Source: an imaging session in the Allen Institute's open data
# Some of the loudest cells in two motion areas prefer motion that goes nowhere

Areas AL and AM of the mouse visual cortex are known for responding to coherent motion, in which many things move the same way. In this mouse, several of their most strongly driven cells wanted the opposite. Five cells near the cortical surface responded vigorously to a screen of dots with no common direction, and faded as the dots fell into line. About 50 µm from the strongest of them sat a cell that ignored the full screen and answered only a small, lone patch of dots. In primary visual cortex (V1), a few cells waited for two streams of dots to run against each other.

Much of the strongest activity here therefore depended on how the dots were laid out: whether they were disorderly, isolated or in conflict. These are results from one session in one animal, and several rest on a handful of very reliable cells.

## The circuit and the experiment

V1 receives the retinal image through the thalamus and passes it to a ring of higher areas. Three of these, the anterolateral (AL), rostrolateral (RL) and anteromedial (AM) areas, are usually grouped as the mouse's stream for motion and action. A neuron in any of them is driven from one region of the visual field, its receptive field, and is modulated by what surrounds that region.

A six-month-old male mouse, free to run on a disc, watched a screen for 69 minutes with no task. Its excitatory neurons carried the calcium indicator GCaMP6f. All four areas were imaged together at two depths in layer 2/3, about 115 and 220 µm, giving 450 cell bodies: 137 in V1, 113 in AL, 130 in RL and 70 in AM. Responses are given as ΔF/F, where 1 means a doubling of fluorescence, or as firing inferred from that signal. A cell counts as having a preference when shuffled trials would produce it less than 1% of the time.

After receptive field mapping, drifting gratings, and grey and black screens, the mouse saw 2,024 one-second displays of bright dots on black, half a second apart. The dots filled a central patch roughly 25° wide, or the whole screen uniformly, or the patch and its surround with different directions. "Full screen" below covers the last two. Coherence, the share of dots moving together, was 60% or 100%, and occasionally 0%.

The ordinary results were present. The fastest cells responded within about 70 ms. Uniform dots revealed direction tuning in 31% of V1 cells, 19% in AL, 5% in RL and 9% in AM. The surround's direction could be read from held-out trials 80% of the time in V1, 67% in AL, 57% in RL and 46% in AM, against 25% by chance.

One accident of placement matters throughout. V1 receptive fields lay about 20° left of the patch's centre, near its left edge, and AL fields lay about 10° below the centre. The few that could be mapped in RL and AM were about 40° from it.

## Five cells that prefer disorder

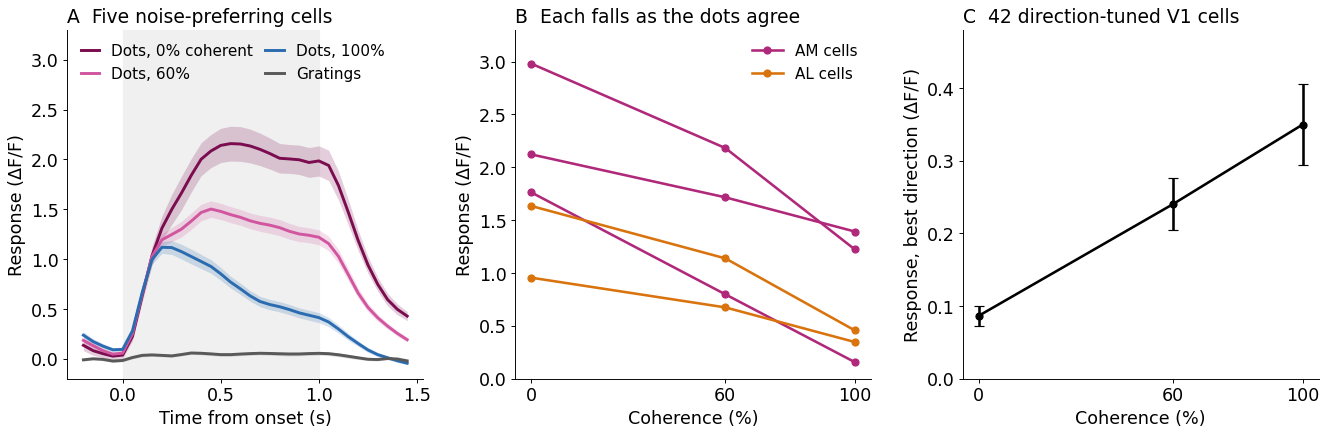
Activity was very unevenly shared. The median cell averaged 0.02 ΔF/F during full screens, and only seven exceeded 0.5. Five of those seven preferred incoherent dots. Three were in AM and two in AL, all at the shallower depth.

Their mean response was 1.89 at 0% coherence, 1.30 at 60% and 0.71 at 100% (panels A and B; here and below, grey marks the stimulus and bands show standard errors). Each responded more to pure noise than to any of the eight fully coherent directions. All had some direction tuning too, and the strongest answered leftward motion at 60% at least as well as noise. They were silent on a black screen and for the lone patch, and the gratings gave an average of only 0.05. A survey with those gratings alone would have missed most of them.

Direction-tuned V1 cells behaved conventionally, rising from 0.09 to 0.35 as motion in their best direction became coherent (panel C). So did one of the seven, a deeper AL cell that gave 0.2 for noise and 2.6 for coherent motion in its best direction. Averaging over all displays favours broadly tuned cells; judged by its best full screen, this was the loudest cell in AL.

The preference for noise developed during the stimulus. For the first 0.15 s the five cells rose alike at every coherence. Coherent dots then lost their hold, and in the second half of the display noise drove five times as much firing. The ordering held when the mouse stood still and in each third of the session. It belonged to the cell bodies, whose raw fluorescence rose by 13–32% while the surrounding mesh of axons and dendrites rose by 2–5%.

Weaker versions occurred in every area. In all, 47 cells preferred 60% to 100% coherence, and 44 of these also averaged more on the separate pure-noise trials than at 100%. Another 64 cells preferred 100% to 60%.

Sit and Goard (2020), imaging whole areas, found that AM followed coherence more closely than any other. Most of AM here agrees with them: without its three noise-preferring cells, its mean response doubled from 0% to 100% coherence. But those three supplied 72% of the summed full-screen response of the 70 AM cells, enough to reverse the average.

A plausible mechanism is that these cells pool inputs tuned to many directions, each of which saturates or tires quickly. Coherent motion would exhaust one set of inputs, while noise would keep recruiting others. They could instead be responding to local flicker, which this experiment cannot separate from disorder of direction.

## The five rise and fall together across areas

AL and AM lie on opposite sides of V1, yet their noise-preferring cells fluctuated together. After allowing for the stimulus, running, pupil size, gaze and slow drift, the trial-to-trial correlation between the AL and AM members averaged 0.37, with all six pairs between 0.25 and 0.43. Other well-driven AL–AM pairs had a median of 0.01. Before the dots began, when the five were nearly silent, their correlation was only about 0.03.

These cells behave like one channel spread over two areas, perhaps fed by a shared input. The higher visual thalamus, which reaches both areas, is one candidate. A simpler possibility is that all five respond to the same chance features of each random dot pattern.

The five also faded. By the last third of the dot presentations they gave 42–60% of their early response, while 51 other well-driven cells, mostly in V1, kept a median of 98%. Their resting fluorescence changed by 12% at most, so loss of focus is an unlikely explanation. But the two cells that answered the lone patch most strongly also halved. The fading may therefore reflect wear on hard-driven cells, or on the indicator inside them, rather than anything the five share.

## Other cells prefer a lone patch

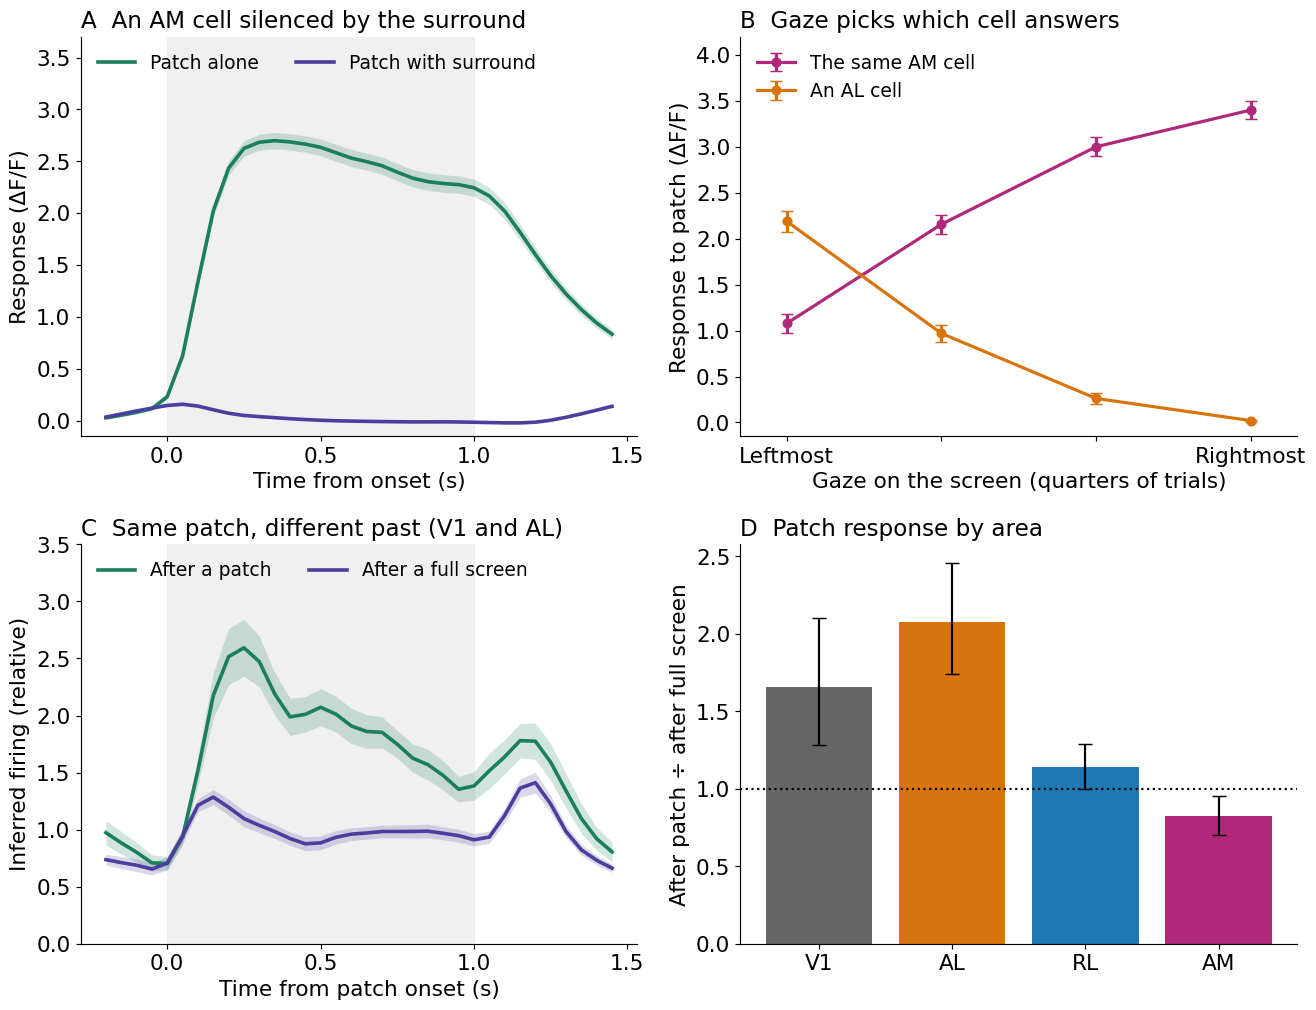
Seventy-eight cells (17%) were more active for the patch alone than for a full screen, against about twice as many with the opposite preference. Only four of the 78 cared which way the patch moved. Their responses were mostly small, with a median of 0.06 ΔF/F, but most were doing more than recovering in the dark, since 57 were over twice as active with the patch as on a black screen.

The extreme case was the AM cell mentioned at the start (panel A). It gave 2.41 ΔF/F for the patch alone and 0.05 once a surround was added. On trials following a full screen, it exceeded 0.5 for 89% of lone patches and for just 2 of 1,309 full screens. Direction and coherence made almost no difference. A surround moving opposite to the patch silenced it as completely as one moving nearly the same way. A full screen is also much brighter than a patch, but for this cell size itself mattered: on a grey background, it gave about 2 for a small, well-placed grating and 0.01 for a large one.

Gaze affected about half of these cells, some of them drastically (panel B). From the leftmost to the rightmost quarter of eye positions, the AM cell's response grew from 1.1 to 3.4, while that of an AL cell fell from 2.2 to 0.02. Both trends held in the stationary mouse. V1 activity during the patch grew fourfold over the same range, and AL activity halved. This fits the maps, since looking right carries the left-lying V1 and AM fields towards the patch. In the two cells shown, eye position accounted for half or more of the trial-to-trial variation.

Surround suppression, which other work attributes partly to somatostatin interneurons that pool activity over a wide region, is the probable mechanism. There is a puzzle, though. The AM cell's receptive field peaked at least 40° from the patch's centre, with only a weak fringe reaching the patch. RL, whose fields also missed it, held 35 of the 78 patch-preferring cells. Thirty RL cells fired when the patch vanished, against seven when a full screen did. On a black background, faint receptive field fringes or light scattered inside the eye may be enough to drive cells far from the stimulus.

## A full screen weakens the next patch for seconds

Repeating a stimulus usually shrinks the response. Here, a patch that followed a patch evoked more firing than one that followed a full screen (panels C and D above; the error bars in D are 95% intervals). Across all cells the ratio was 1.7 in V1 and 2.1 in AL. Thirty-four of the 250 cells in these two areas showed the increase individually, and one showed a decrease. One deeper AL cell went from 0.42 to 2.29 ΔF/F. The areas whose fields missed the patch behaved differently, with ratios of 1.1 in RL and 0.8 in AM.

The natural reading is that the full screen leaves a suppression behind it. Relative to a patch arriving 0.5 s after a full screen, V1 and AL responded 1.7 times as strongly at 2 s and 2.4 times as strongly at 3.5 s or more, though the last figure rests on 12 trials. The suppression depended little on the direction or coherence of the earlier dots. Responses to a full screen changed much less, being 15% larger after a patch in V1 and 20% smaller in AL.

The effect was similar during running and rest. Leftover calcium cannot explain it all, because the ratio was still 1.6 when cells began the trial at baseline. The pupil is a harder rival, being about 50% wider after a patch and so admitting over twice the light. The AL effect survived allowing for pupil size, even in a small set of stationary trials with similar pupils. The V1 effect remained only under some ways of allowing for it, so the pupil may be the explanation there.

In AL at least, the cause is probably a loss of sensitivity to light or contrast that takes a few seconds to recover and matters most for weak stimuli. It could begin in the retina or in depressed thalamic synapses. A small object thus drives these areas best when the screen has been mostly dark for a few seconds.

## A few V1 cells detect opposing streams

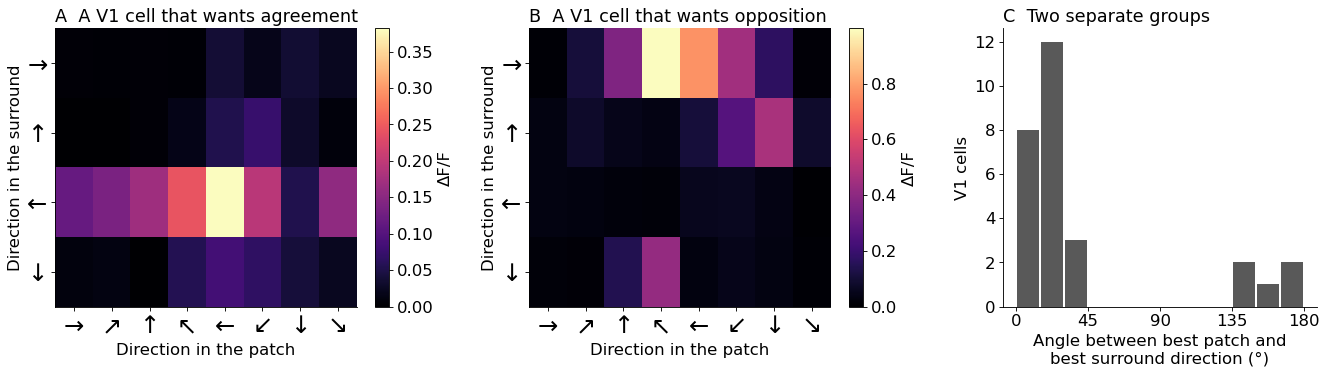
With a surround present, the patch's direction influenced 37 of 137 V1 cells and only 4 of the 313 cells elsewhere. Twenty-eight V1 cells were tuned to the directions of both patch and surround, and their inferred firing sorted them into two groups (panel C). In 23, the two preferred directions lay within 45° of each other, as expected of an ordinary receptive field straddling the border (panel A). In five, they were 137–173° apart.

The clearest of the five (panel B) gave 1.00 ΔF/F on held-out trials when the patch moved up and left against a rightward surround. The same patch alone gave 0.01. Uniform motion in the patch's direction gave 0.08, and in the surround's direction 0.01. Neither ingredient did much without the other. Roughly opposed vertical streams gave nearly half the best response.

All five favoured roughly the same arrangement. A leftward or up-left patch in a rightward surround gave them an average of 0.43. Reversing both motions, which preserves the amount of conflict, gave 0.03, although at least one other V1 cell preferred that reversal. A border between directions only 45° apart gave 0.09. Two of the five lay one above the other and may share some signal, so there could be as few as four.

Because this part of V1 looks at the patch's left edge, the favoured arrangement is the one in which the two streams run into each other there. The reversed arrangement pulls them apart. My guess is that these cells detect converging motion, such as occurs where one surface slides behind another. Two neighbouring sets of inputs with opposite preferred directions, followed by a firing threshold, would be enough. Cells that are boosted by an opposing surround are known in the mouse superior colliculus (Barchini and colleagues, 2018), so the signal might also be inherited. Moving the patch would test the idea, since the preferred directions should flip at its right edge.

## The full screen makes the mouse brake

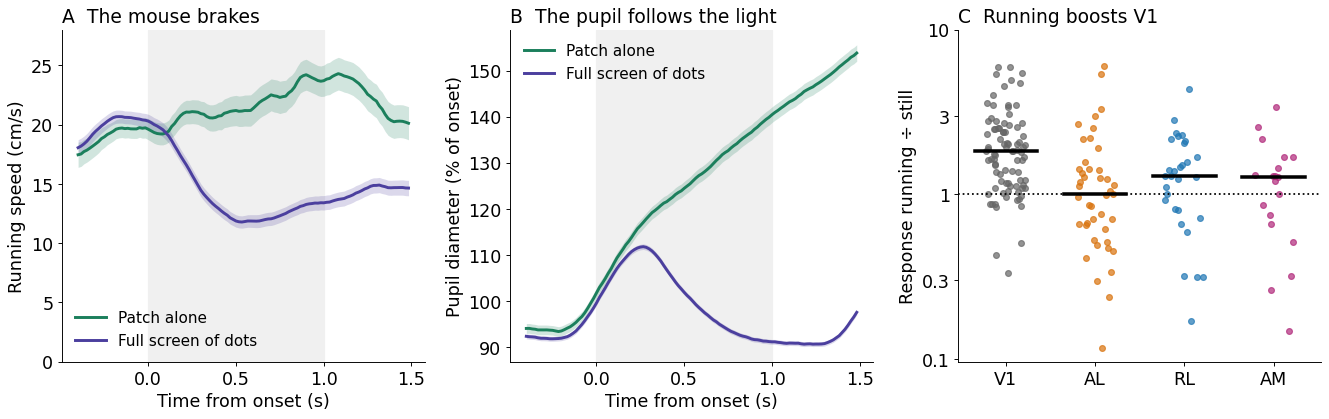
Although nothing was asked of it, the mouse reacted to the dots. If it was running when a full screen appeared, it slowed from 20 to 12 cm/s on average, starting at about 0.15 s and reaching its lowest speed near 0.5 s (panel A). It slowed on 85% of such trials. With a lone patch it sped up slightly, from 19 to 22 cm/s. Braking was similar at every coherence and was still present in the last third of the session, so the trigger was probably the sudden brightening or clutter.

Stronger responses in the five noise-preferring cells went with harder braking, with a correlation of 0.26 after allowing for speed, pupil, coherence and time. Stronger average V1 activity did not. The five are not simply motor cells, since they responded well in the stationary mouse. Other work has shown that a flash of light briefly arrests running through a pathway from visual cortex to the superior colliculus (Liang and colleagues, 2015). This looks like the same reflex, but the correlation does not show that these cells cause it.

The eye also followed the large field. It drifted slightly with the surround, more for leftward than rightward motion, and ignored the direction of the patch. The pupil, already widening after the dark gap, took the same course for the first 0.25 s of either display (panel B). Over the next second it narrowed by 20% for full-screen dots and widened by a further 27% for the patch. The two courses parted too late to explain the AM patch cell, which was already responding at 0.1 s.

## Running amplifies V1 but splits the higher areas

The mouse ran on 26% of dot trials. Running raised full-screen responses in 72 V1 cells and lowered them in one. Among V1 cells that distinguished the dot displays, the median gain was 1.8 (panel C), and it was larger at the shallower depth, 2.3 against 1.6. Arousal without movement did much less: in the stationary mouse, a wide pupil brought a gain of only 1.07.

The higher areas did not share this one-sided boost. In AL, 20 cells rose with running and 29 fell. In RL the counts were 24 and 19, and in AM 13 and 16. Median gains among cells that distinguished the displays were 1.0 in AL and 1.3 in RL and AM, too close to tell the three areas apart. Even the two noise-preferring AL cells disagreed, one increasing 2.5-fold and the other dropping by a quarter.

The V1 gain is well known and is commonly attributed to release from inhibition during locomotion. The higher areas may offset it with inhibition of their own, or their cells may draw on different mixtures of inputs. Each area was sampled at only one site, so differences in the part of the visual field covered could also contribute.

## What the circuit seems to do

In this mouse, V1 held the best account of which way the dots moved, including a rare signal for opposing streams, and running turned that account up. AL and AM had direction-tuned cells too, but several of their largest signals came from cells that cared more about other things. Some answered a screen full of disorder, and others a small patch on an empty background. Whether these are stable cell types, and whether the mouse uses them, will take more animals and experiments that silence them.

